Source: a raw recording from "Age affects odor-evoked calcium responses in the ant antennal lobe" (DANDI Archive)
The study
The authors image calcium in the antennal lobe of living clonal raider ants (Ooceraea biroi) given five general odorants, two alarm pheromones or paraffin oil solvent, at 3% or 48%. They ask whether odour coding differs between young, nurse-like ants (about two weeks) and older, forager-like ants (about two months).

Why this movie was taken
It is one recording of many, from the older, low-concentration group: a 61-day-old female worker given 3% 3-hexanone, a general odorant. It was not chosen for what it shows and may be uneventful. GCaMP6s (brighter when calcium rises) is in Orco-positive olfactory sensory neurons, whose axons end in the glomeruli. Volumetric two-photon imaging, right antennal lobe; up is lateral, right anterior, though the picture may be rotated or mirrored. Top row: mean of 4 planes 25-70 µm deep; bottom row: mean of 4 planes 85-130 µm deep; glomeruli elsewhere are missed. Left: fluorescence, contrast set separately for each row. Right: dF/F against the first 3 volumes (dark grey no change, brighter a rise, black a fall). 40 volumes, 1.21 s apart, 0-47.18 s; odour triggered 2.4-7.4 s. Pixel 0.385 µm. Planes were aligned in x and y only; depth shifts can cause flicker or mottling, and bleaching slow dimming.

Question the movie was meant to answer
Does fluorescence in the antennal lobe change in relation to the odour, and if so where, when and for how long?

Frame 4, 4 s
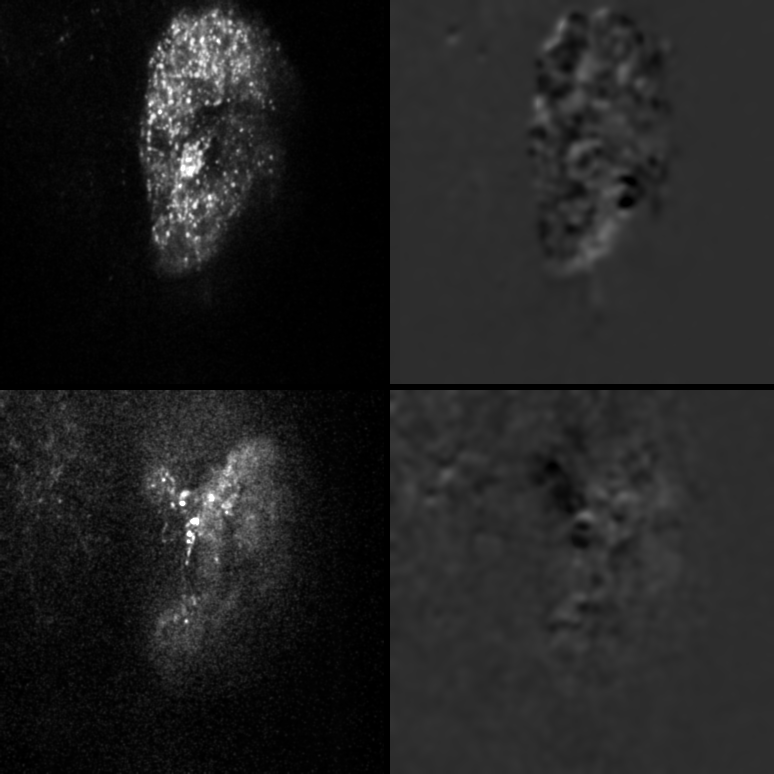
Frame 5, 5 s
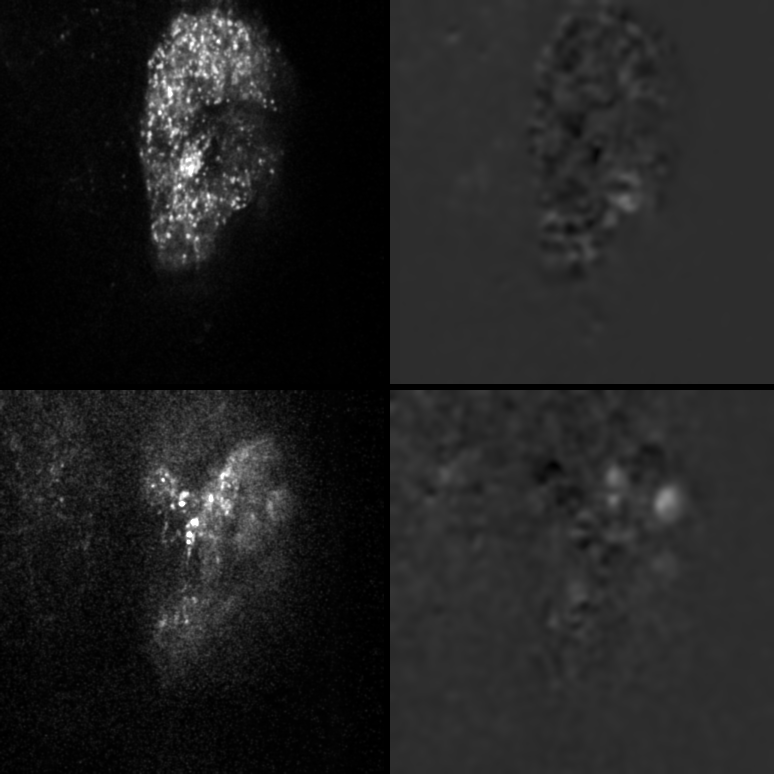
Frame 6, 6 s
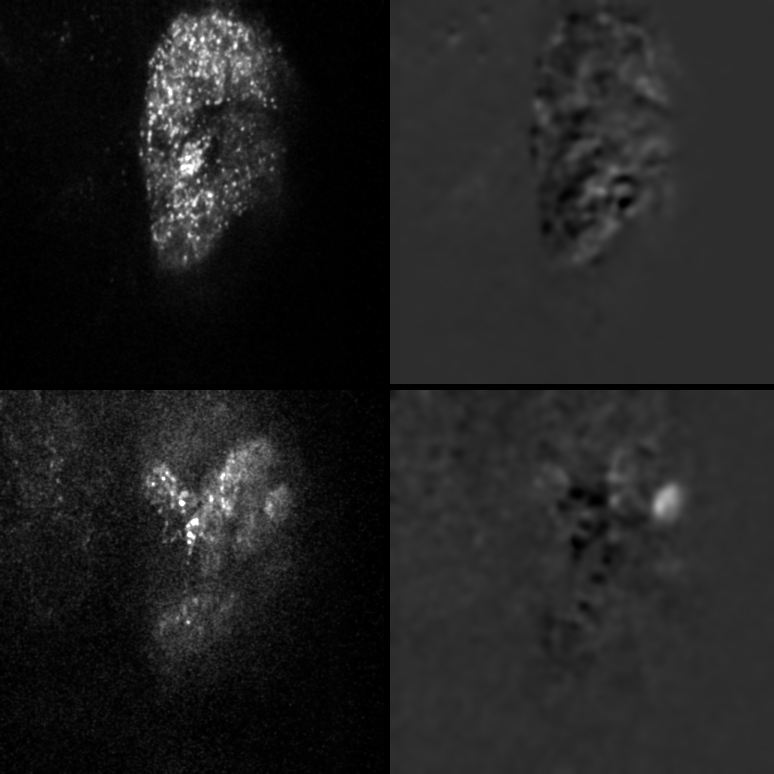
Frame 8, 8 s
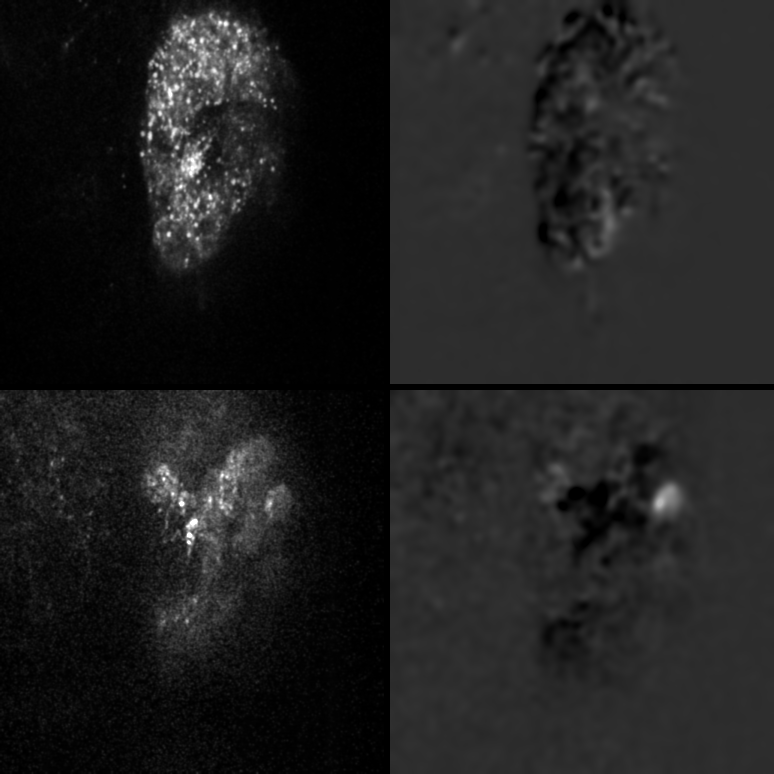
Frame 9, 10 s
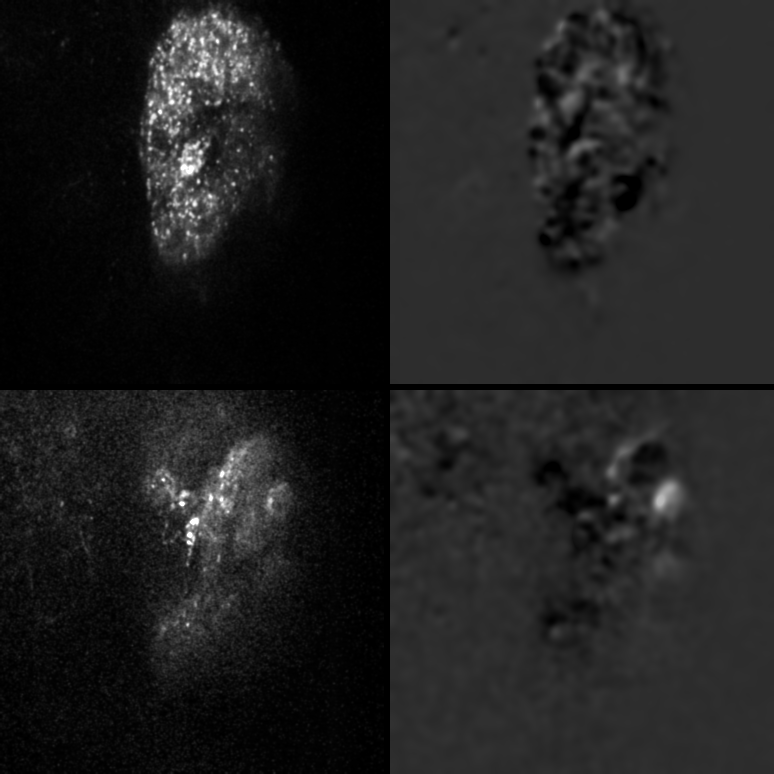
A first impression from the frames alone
Sensory terminals of one glomerulus keep raised calcium for more than 20 s after a 5 s odour pulse. Frames: the oval begins to rise at about 4 s, peaks near 80% at 7 s, is still about 25% at 30 s and reaches about 12% at 36 s, in a fixed place while the tissue around it shifts. Known: GCaMP6s usually decays within seconds, and fly sensory axon responses mostly return to baseline within a 20 s recording. Inference: the receptor neurons keep firing, ketone lingers in the air or sensillum, or the terminals clear calcium slowly. The notes report the same tail in two other ants of this age, so it may belong to this odour-receptor pair. If it is firing, this glomerulus would carry a memory of recent odour.

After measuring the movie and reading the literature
Smell signal in one ant glomerulus fades slowly
In four two-month-old ants (five recordings), one small patch of smell-nerve endings stayed bright for tens of seconds after a 5-second puff of 3-hexanone; the cause is untested, and the study's authors already reported a slow decline to this odour in a named glomerulus that may be this one.

What could not be tested comes first: vapour at the antenna, spikes, alarm-pheromone responses identifying the glomerulus, young ants, and both doses in one ant. Cause and identity therefore remain inference.

The ant's antennal lobe receives sensory axons sorted by receptor into glomeruli. In this 61-day-old worker, 3% 3-hexanone brightens one deep glomerulus near the lobe's edge. After undoing display scaling and subtracting a surrounding ring, fluorescence rises from 3.6 s, peaks at 209% at 7.3 s, is about 56% at 30 s and 22% in the last volume, with a decay constant of about 18 s. The first reader's timing was right, the amplitudes too small.

It repeats in 5 of 5 3-hexanone recordings from four ants, including a second trial of this ant (17 s) and two other ants at 3% (22 and 31 s). It is absent in the one isopropanol movie of the same ant. Compared with same-shaped regions of each movie, the oval beats all others at 19-24 s in 4 of 5 recordings and at 29-33 s in 3 of 5; in the other two, 1.1% and 3.5% of regions match it. The last 10 s is not firm. Tissue motion contributes there: in the second trial the tail residual follows tissue match (r = 0.66), though not in the main movie (-0.06). Averaging four planes could mix stacked glomeruli but could not create the odour-locked rise.

In the single ant given 48%, the corresponding oval keeps 63% of its early level at 46 s; dose and individual are confounded. Is it special? Among other clearly responding sites, 21 of 24 decay faster at 19-24 s, but in one 3% ant 0 of 2 did. At 48%, 11 of 12 other sites also decline slowly, keeping 0.47-0.76; in one 3% ant the other nine ranged from -0.06 to 0.70. Residual 3-hexanone acting on a sensitive receptor fits these best (about 50%); sustained firing (25%) and slow calcium clearance (20%) remain. Different tails argue against one shared clearance rate, not against lingering odour read by receptors of different affinity. The 'memory of recent odour' is untested.

The source paper, opened, already says that 3-hexanone responses in PG_b declined more slowly in old than young ants, at 48%. That our oval is PG_b is inference; PG_a and G4 also respond in old ants. Fly sensory axons mostly return to baseline within 20 s but some responses are prolonged; carpenter ant projection neurons return over several seconds. What is left as new is small: the slow tail is also present at 3%, in three ants.

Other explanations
(1) Continued firing or slow receptor offset after the vapour has gone, about 25%. Untested. For: the oval is slower at 19-24 s than 21 of 24 other clear sites: 1 of 1, 0 of 2, 9 of 9 and 11 of 12 in the four recordings that had any; the main movie had none. Against: 3 of 24 were slower, and unequal affinity for the same falling vapour would also give unequal tails. (2) Slow calcium clearance or indicator buffering in these terminals, about 20%. Untested. For: near-exponential tail at 3%. Against: a 48% plateau rather than immediate decay (1 ant). (3) Depth motion or bleaching, under 5% for the tail as a whole but a real risk late. For: r = 0.66 between tail and tissue match in the second trial; other regions match the oval late in some recordings; a late spot rises elsewhere in the main movie. Against: odour-locked onset in 5 of 5, persistence after ring subtraction. (4) A memory of recent odour: no readout here, untested.

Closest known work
Nearest, opened: PMC11265976. Same lab, line, age, odour and indicator, slow decline to 3-hexanone in PG_b of old ants; differs in using 48% and comparing with young ants. Left as new: only that a slow tail is also seen at 3% in 3 ants (4 recordings), at a site that may be PG_b. PMC5960692 (opened by passages): fly sensory axons, some odour-specific prolonged responses, most glomeruli back to baseline within a 20 s recording, pulses checked with a photoionisation detector. PMC2841603 (opened by passages): carpenter ant projection neurons, return over several seconds after a 1 s pulse, some prolonged. The lab's earlier paper (reference 18) was not found in the open collection. Other searches gave no closer result.

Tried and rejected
Motion, bleaching and saturation as the source of the whole tail, though not excluded for its last 10 s. My earlier statement that the oval is the slowest glomerulus was narrowed: true outright in 2 of 4 comparable recordings. My earlier statement that slow decline is common to this odour was narrowed to the one 48% ant. Exponential fits with a free offset were unstable and not used. Unscreened secondary sites in a check gave mixed ratios, many above the oval's in the second trial, judged motion-contaminated; a check repeated the comparison for sites with early response above 0.4.

